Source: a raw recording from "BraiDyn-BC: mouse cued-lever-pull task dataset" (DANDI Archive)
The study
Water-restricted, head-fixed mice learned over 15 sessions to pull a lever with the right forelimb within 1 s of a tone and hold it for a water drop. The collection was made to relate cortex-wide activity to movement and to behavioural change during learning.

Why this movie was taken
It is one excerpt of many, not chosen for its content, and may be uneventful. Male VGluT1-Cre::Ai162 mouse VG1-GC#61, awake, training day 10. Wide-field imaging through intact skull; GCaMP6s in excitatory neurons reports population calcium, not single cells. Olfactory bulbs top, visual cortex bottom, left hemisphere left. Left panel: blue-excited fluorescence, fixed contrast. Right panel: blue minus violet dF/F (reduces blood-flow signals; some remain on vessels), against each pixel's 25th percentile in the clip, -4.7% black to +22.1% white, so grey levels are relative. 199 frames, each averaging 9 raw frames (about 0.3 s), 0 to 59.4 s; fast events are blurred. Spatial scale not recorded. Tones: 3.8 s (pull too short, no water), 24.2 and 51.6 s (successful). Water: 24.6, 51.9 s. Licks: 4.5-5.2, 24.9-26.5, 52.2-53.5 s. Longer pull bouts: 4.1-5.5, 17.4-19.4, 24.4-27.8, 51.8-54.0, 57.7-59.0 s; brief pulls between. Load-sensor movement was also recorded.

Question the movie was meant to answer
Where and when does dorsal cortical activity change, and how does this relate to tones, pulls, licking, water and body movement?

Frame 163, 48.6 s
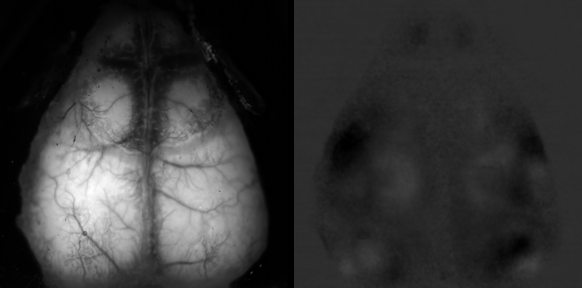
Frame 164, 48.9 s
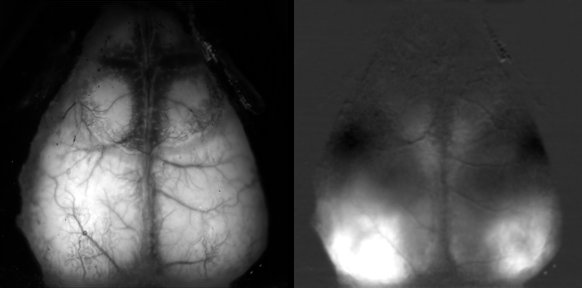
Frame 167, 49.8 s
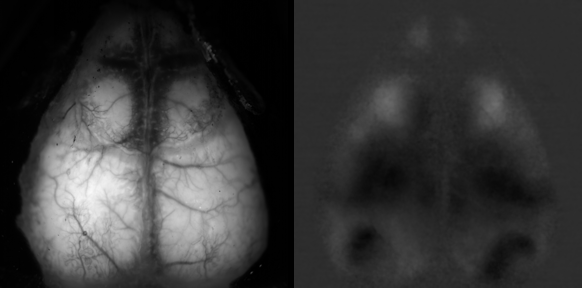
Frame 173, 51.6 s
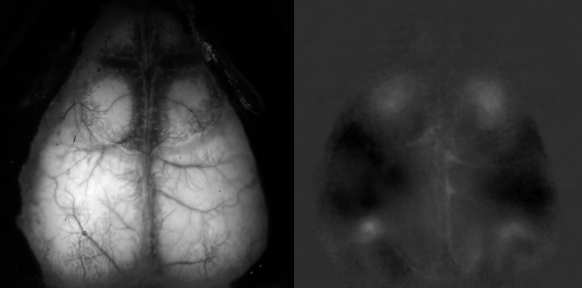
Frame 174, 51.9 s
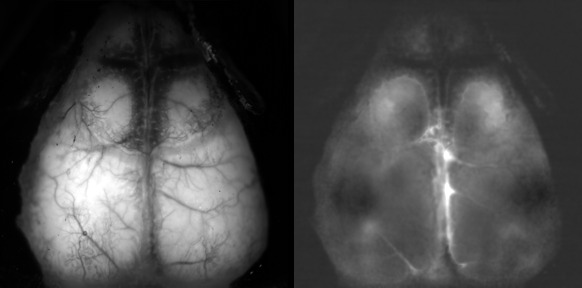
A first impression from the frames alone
Abrupt bilateral visual-cortex burst with no listed event. Seen: at 48.9 s both visual areas go from near or below reference to very high signal within one 0.3 s frame, saturating the dF/F scale on the left. Raw fluorescence also rises there, while the sinus stays dark and lateral somatosensory cortex stays low. A weaker bilateral burst occurs at 40.2 s with the opposite side bias (right stronger). No tone, pull, lick or water is listed. Known: interictal-like events occur in some GCaMP6 lines but are typically absent in visual cortex (PMC5604087). Inference: an eye movement or blink, stray light, spontaneous synchrony or abnormal excitability could each cause it. The switch in the stronger side argues against a fixed optical gain difference.

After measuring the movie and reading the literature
Sudden paired visual-cortex bursts in a still mouse
In a head-fixed mouse sitting nearly still in the dark, the visual areas on both sides of the brain flared together within a third of a second and faded within about a second with no listed sound, pull, lick or reward, and bursts of this size appear in 4 of 6 one-minute clips, from 2 of 4 mice; their cause is untested.

Said first: the test that would decide the cause, alignment to eye video, could not be run. What follows establishes the event, not its driver.

At 48.9 s both visual areas light up together. In one 0.3 s frame corrected fluorescence rises from about baseline to at least 21.6% (left, display-clipped) and 16.1% (right), fades over two frames and dips to about -4%. A smaller burst at 40.2 s has the opposite side bias.

Raw-data handling did not create it. The raw blue signal rises 20.7% and 15.7% while somatosensory and frontal cortex change by under 2% and dark corners by a few units. Frame shift is at most 0.02 px. Averaging nine frames blurs the onset and could hide a left-right lag, but cannot invent a three-frame rise. The 25th-percentile baseline is fixed per pixel within the clip, so it changes scale, not timing. One-minute excerpts limit the counts and say little about rates.

Brief bursts with both sides rising at least 10% number 8, in 4 of 6 clips and 2 of 4 mice: all three clips of this mouse and the single clip of VG1-GC#52. Six of the 8 lie over 1 s from any logged event, and three occur in a resting session without tones or rewards. Two mice show none; their visual rises are mostly slower and cortex-wide.

Several measurements cut against a tidy story. Over all 14 brief peaks, 7 lie away from logged events where about 6 are expected, so bursts neither follow nor avoid the task. Frontal cortex follows strongly in 3 of 14. Undershoot appears in 3 of 8 large bursts. A preceding low somatosensory state holds in 2 of 5 clips, uncorrected.

For cause, I lean, at about 50%, to an unlogged saccade or blink. Mouse V1 responds to saccades even with silenced retinas (PMC9534749). But two mice without large bursts weaken this, and spontaneous bilateral activity (30%) is a serious rival. The nearest paper opened, PMC6510533, describes bilateral ongoing activity in still mice, weighted to the midline; the lateral, visual-confined form is what remains different. Interictal-like events usually favour frontal and somatosensory cortex, and the source authors report none, so I give that 8%.

The observation is confirmed. The reader's list of causes is partly supported: light on the camera is excluded and abnormal excitability is unlikely, while eye events and spontaneous synchrony stay open. The dataset's 100 Hz right-eye video could settle it.

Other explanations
1) Spontaneous bilateral ongoing activity (30%). For: low movement around 48.9 s; bilateral ongoing activity occurs without movement (PMC6510533). Somatosensory signal was low before brief peaks in 2 of 5 clips tested (p 0.025, 0.040) but not in 3 (p 0.26, 0.32, 0.54); uncorrected, so not established. Against: published activity is strongest near the midline and less bilateral in monocular V1.
2) Unlogged light reaching the eyes (10%). For: visual input drives VISp then MOs (PMC8324299). Against: darkness, light shield, opaque cement; M2 follows by >=5% in only 3 of 14 brief peaks, and 1 of 8 large bursts by peak alignment.
3) Interictal-like excitability (8%). For: brief, large, bilateral. Against: published events favour frontal/somatosensory cortex and the authors report none in these animals. No LFP; not excluded.
4) Imaging or processing artefact (2%): see a check and 36 checks.

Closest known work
Nearest: PMC6510533 (opened, passages): bilateral ongoing wide-field activity in still mice; same in being bilateral and movement-free, differs in being midline-weighted and less bilateral in monocular V1. What is left as new is only the brief, lateral, visual-confined form, with cause unknown.
PMC9534749 (opened, passages): saccade responses of V1 neurons with and without retinal input; electrophysiology with eye tracking, not bilateral wide-field.
PMC10506534 (opened, passages): 9.4% of visual neurons saccade-responsive, more in Ai148/Ai162; two-photon, not population bursts.
PMC5604087 (opened): interictal-like events; brief and symmetric, but mostly frontal/somatosensory. It says they can sometimes be seen in visual cortex, so the reader's 'typically absent' is a little strong.
PMC8324299 (opened, passages): stimulus-driven VISp then MOs.
PMC12307678 (opened, passages): source.
PMC11136495, PMC5328594, PMC5883328: search listing only.

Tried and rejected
Not runnable: alignment to eye/face video, unaveraged frames, light logs, true violet frames, LFP.
Came out against my reading: (a) bursts do not avoid task events: 7 of 14 brief peaks lie >1 s from a logged event, against about 6.0 expected from the share of such time; (b) frontal follow-on is not general, 3 of 14; (c) undershoot of >=1 point below the pre-burst level in only 3 of 8 large bursts; (d) two mice lack large bursts; (e) low somatosensory state holds in 2 of 5 clips.
The violet estimate already dips 0.6-3.3 points at all 14 peaks, slightly inflating corrected values; it may be partly reconstruction error, and cannot make a 20% raw rise.
First detector required little somatosensory change and missed frames 107 and 112 of rec_16131010; its p-values are not used. Some brief peaks are small notches on slow rises, such as rec_16131123 frame 174 (rises 0.1 and 2.1), so the >=10% rule is used for counts.
A ring with an early-fading centre was not supported by box traces.

